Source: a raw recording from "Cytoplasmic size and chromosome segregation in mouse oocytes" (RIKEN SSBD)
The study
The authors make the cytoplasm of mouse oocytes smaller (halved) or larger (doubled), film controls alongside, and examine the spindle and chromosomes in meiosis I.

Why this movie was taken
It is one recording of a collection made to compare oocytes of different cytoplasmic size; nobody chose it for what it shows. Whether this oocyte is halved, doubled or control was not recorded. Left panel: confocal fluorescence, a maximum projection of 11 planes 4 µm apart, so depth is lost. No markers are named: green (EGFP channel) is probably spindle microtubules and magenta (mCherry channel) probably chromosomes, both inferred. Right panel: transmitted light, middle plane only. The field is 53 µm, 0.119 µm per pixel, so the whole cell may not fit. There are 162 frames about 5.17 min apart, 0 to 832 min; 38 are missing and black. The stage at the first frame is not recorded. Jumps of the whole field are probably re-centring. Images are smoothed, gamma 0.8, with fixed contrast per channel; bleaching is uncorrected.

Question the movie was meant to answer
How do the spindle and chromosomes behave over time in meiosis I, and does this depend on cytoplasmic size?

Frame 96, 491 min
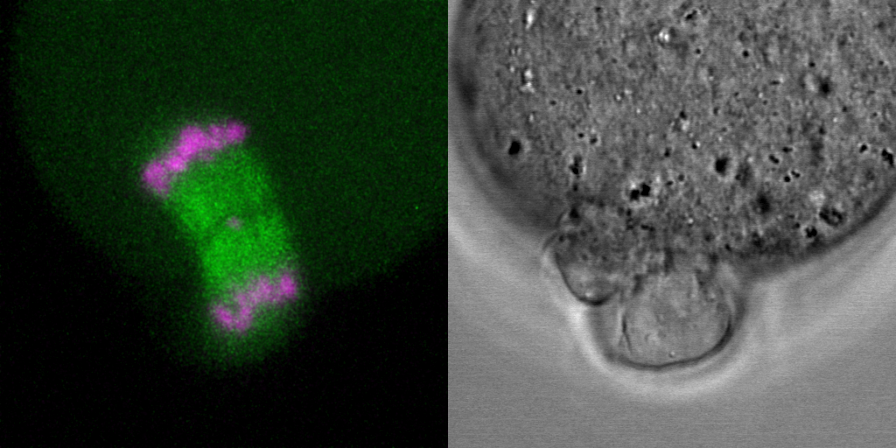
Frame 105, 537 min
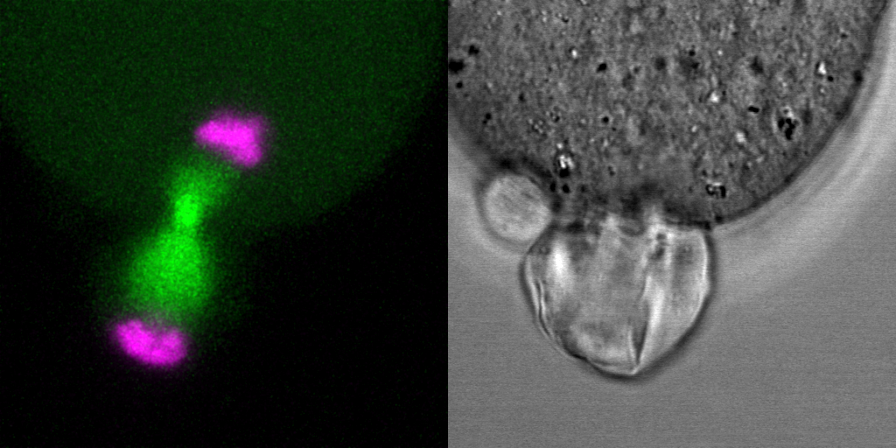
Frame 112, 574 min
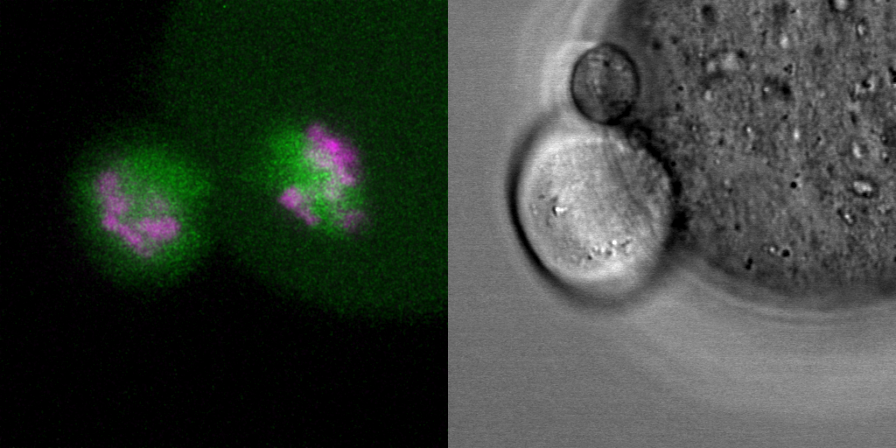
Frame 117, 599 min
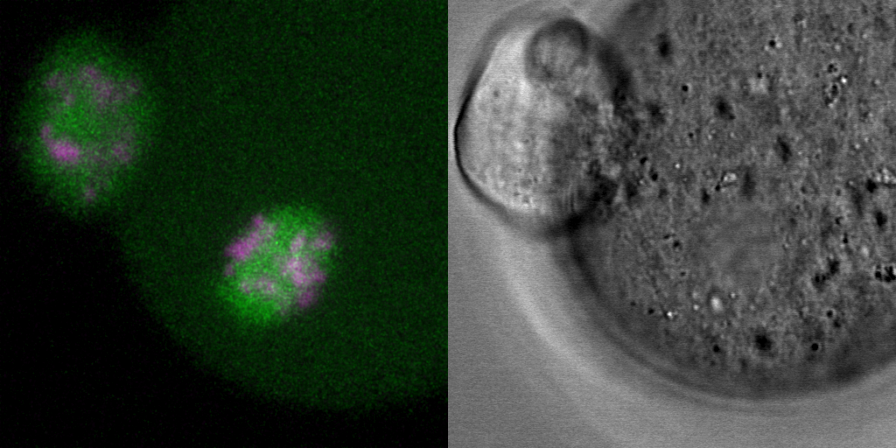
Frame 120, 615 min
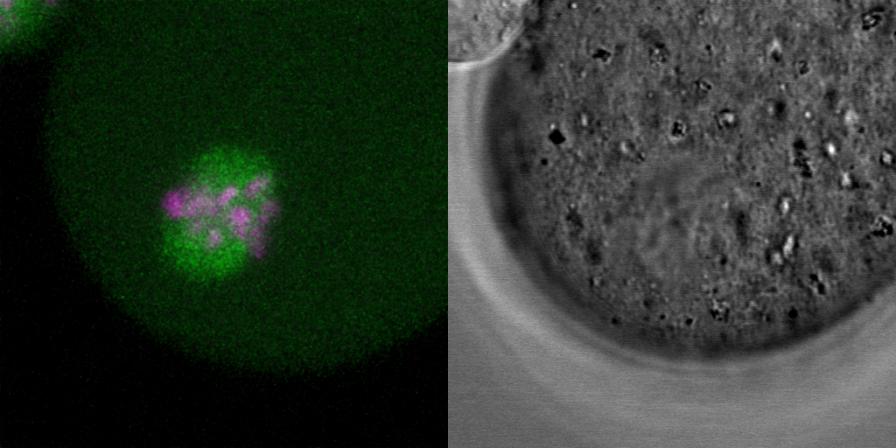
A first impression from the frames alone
The polar body is rich in the microtubule reporter and holds chromosomes, yet builds no clear spindle while the oocyte does. Seen: at 574-589 min the diffuse probable microtubule signal in the polar body is clearly brighter than in the oocyte's cytoplasm. Its chromosomes scatter and dim while the oocyte assembles a bipolar spindle. Inference: the small polar body received about half the anaphase spindle, so released tubulin or reporter is concentrated there. Scarce spindle material is then an unlikely reason for the failure. It may instead lack active organizing centres, Cdk1 activity or room. This is a natural extreme-small-cytoplasm comparison inside one recording. A reporter that binds microtubules need not track free tubulin.

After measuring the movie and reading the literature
Polar body's missing spindle may only be late
After a mouse egg cell divides, its small sister cell is two to three times brighter in the spindle marker than the egg's cytoplasm and shows no visible spindle for about two hours, but the one other such cell we could examine held a large spindle-like mass slightly later, so a failure is not shown and a delay is possible but unproved.

A mouse oocyte ends meiosis I by casting half its chromosomes into a small polar body. The first reader saw a polar body bright in the probable microtubule reporter that built no spindle while the oocyte did, and proposed a failure despite ample material.

The tests that would decide between failure and delay could not be run. The main polar body leaves the field at frames 119-120, and no single planes, envelope marker or Cdk1 readout exists. There are two polar bodies in four movies.

The appearance is real in this cell. At 574-605 min the polar body is 2.5-3 times as green as the oocyte's cytoplasm, or 1.7-2 times if the display hides a generous floor. Its green is a smooth dome with no bounded body like the oocyte's spindle. Its chromatin spreads and dims while the oocyte's signal holds, which argues against bleaching. The shell shape at frame 116 might suggest loosened chromatin, but fine texture did not change, so decondensation is not shown.

The source of the excess is inferred. Much of the late spindle's projected area lies on the polar-body side, so release of reporter there is plausible. A projection cannot balance the amounts, and a microtubule binder need not report tubulin.

The failure is not established. The one other polar body, followed in transmitted light from frame 108 to 116, held discrete chromosomes and a green body about 20 by 10 um by roughly 125-140 min after anaphase. Relative to cytoplasm it was 8.4-fold bright, against 5.4 for the oocyte's own spindle. Main was last seen whole at about 114 min. Its core lengthened in the last two frames, but so did the whole polar body.

A lag, however, is not demonstrated either. In the other movie the polar body was entering the imaged stack: its chromatin total rose 2.5-fold and the oocyte's cytoplasm about 29%. Its early smooth look and later brightening are therefore partly depth. No polar body shows both stages cleanly (0 of 2). What remains is that one polar body held a large spindle-like mass, so lack of room is not a general barrier. Bipolarity cannot be judged in projection, and a small or tilted spindle could be hidden in main by the projection, the 4 um planes and smoothing.

Timing is my preferred reading at about 50%; true failure, death and a hidden spindle stay open.

The source paper could not be read; its abstract does not mention polar bodies. The nearest paper opened, PMC4418673, shows oocytes without spindles and with nuclei after Cdk1 loss at this stage, not untreated polar bodies. Ten searches found no time course for these. From memory, polar-body spindles are known, so interest is low.

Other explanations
1. This PB truly fails (organisers, Cdk1 or other), about 25%. For: no spindle by about 114 min in 1 of 1, while the oocyte has one by frame 112 (83 min). Against: late elongation, weak. The large mass in other2's PB shows that lack of room is not a general barrier (1 of 1), but says nothing certain of this cell.
2. Dying or leaky PB, about 15%. For: mouse first PBs are mostly naturally apoptotic (stated in PMC10167372); chromatin dims and spreads. Against: reporter is retained, outline smooth, chromatin in several clumps. A compact magenta dot beside a green body in other2 at frames 178-181 was not traced to this PB.
3. A small or tilted spindle already there but hidden by the maximum projection, 4 um planes and smoothing, about 10%. It cannot be excluded without single planes; the dome shape argues only weakly against it.
Separate question: whether the brightness excess is an artefact, about 5%. It survives a generous hidden floor, but depth attenuation in the larger oocyte is uncorrected.

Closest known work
Nearest opened: PMC4418673. Mouse oocytes normally skip interphase after PB extrusion and rebuild a spindle; nicotinamide or Cdk1 inhibition gives decondensed chromatin in a nucleus and no bipolar spindle; also a first PB that had divided after flavopiridol at metaphase II. Same: chromatin and spindle state after MI. Differs: drug-treated oocyte, not the time course of an untreated PB. Left as new here: one untreated PB without a visible spindle to about 114 min, and one with a spindle-like mass at about 125-140 min.
PMC7253481 (opened): EGFP-Map4 and H2B-mCherry, rapid MII spindle reformation in the oocyte; PB spindle not described in the passages read.
PMC10167372 (opened): PB transfer; most mouse first PBs apoptotic; no time course.
PMC6168559 (opened): no match for PB spindle terms.
PMC3256179 (opened): symmetrical MI; passages read do not cover spindle reassembly in a small cell.
PMC4728387, PMC11222656 (abstracts only): cytoplasm and spindle size; tubulin concentration in worm meiosis.
From memory, untested: first PBs with their own spindle in fixed mouse eggs, and first-PB chromosomes supporting development.

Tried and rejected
Smooth-to-discrete chromatin in other2 as proof of an interphase-like state: dropped, depth-confounded. The same in main: texture flat, dropped to 'spread and dim'. Mass balance of spindle to diffuse pool: not valid on maximum projections. Late PB brightness, frames 136-143: only its edge is in view. Vesicle beside the PB as cytoplasm-only control: too faint. Bleaching: main oocyte cytoplasm 20.1 to 19.6 over frames 112-118, chromatin steady. Size effect: circle fits give 57-59 um in main, 57-58 um in other2, 55-75 um in other3 and other4; treatment unknown and n too small. Neighbour's PB mistaken for other2's own: not supported, continuous from frame 108 to 116, though the gap at frames 99-107 is bridged only by a bright out-of-focus patch.

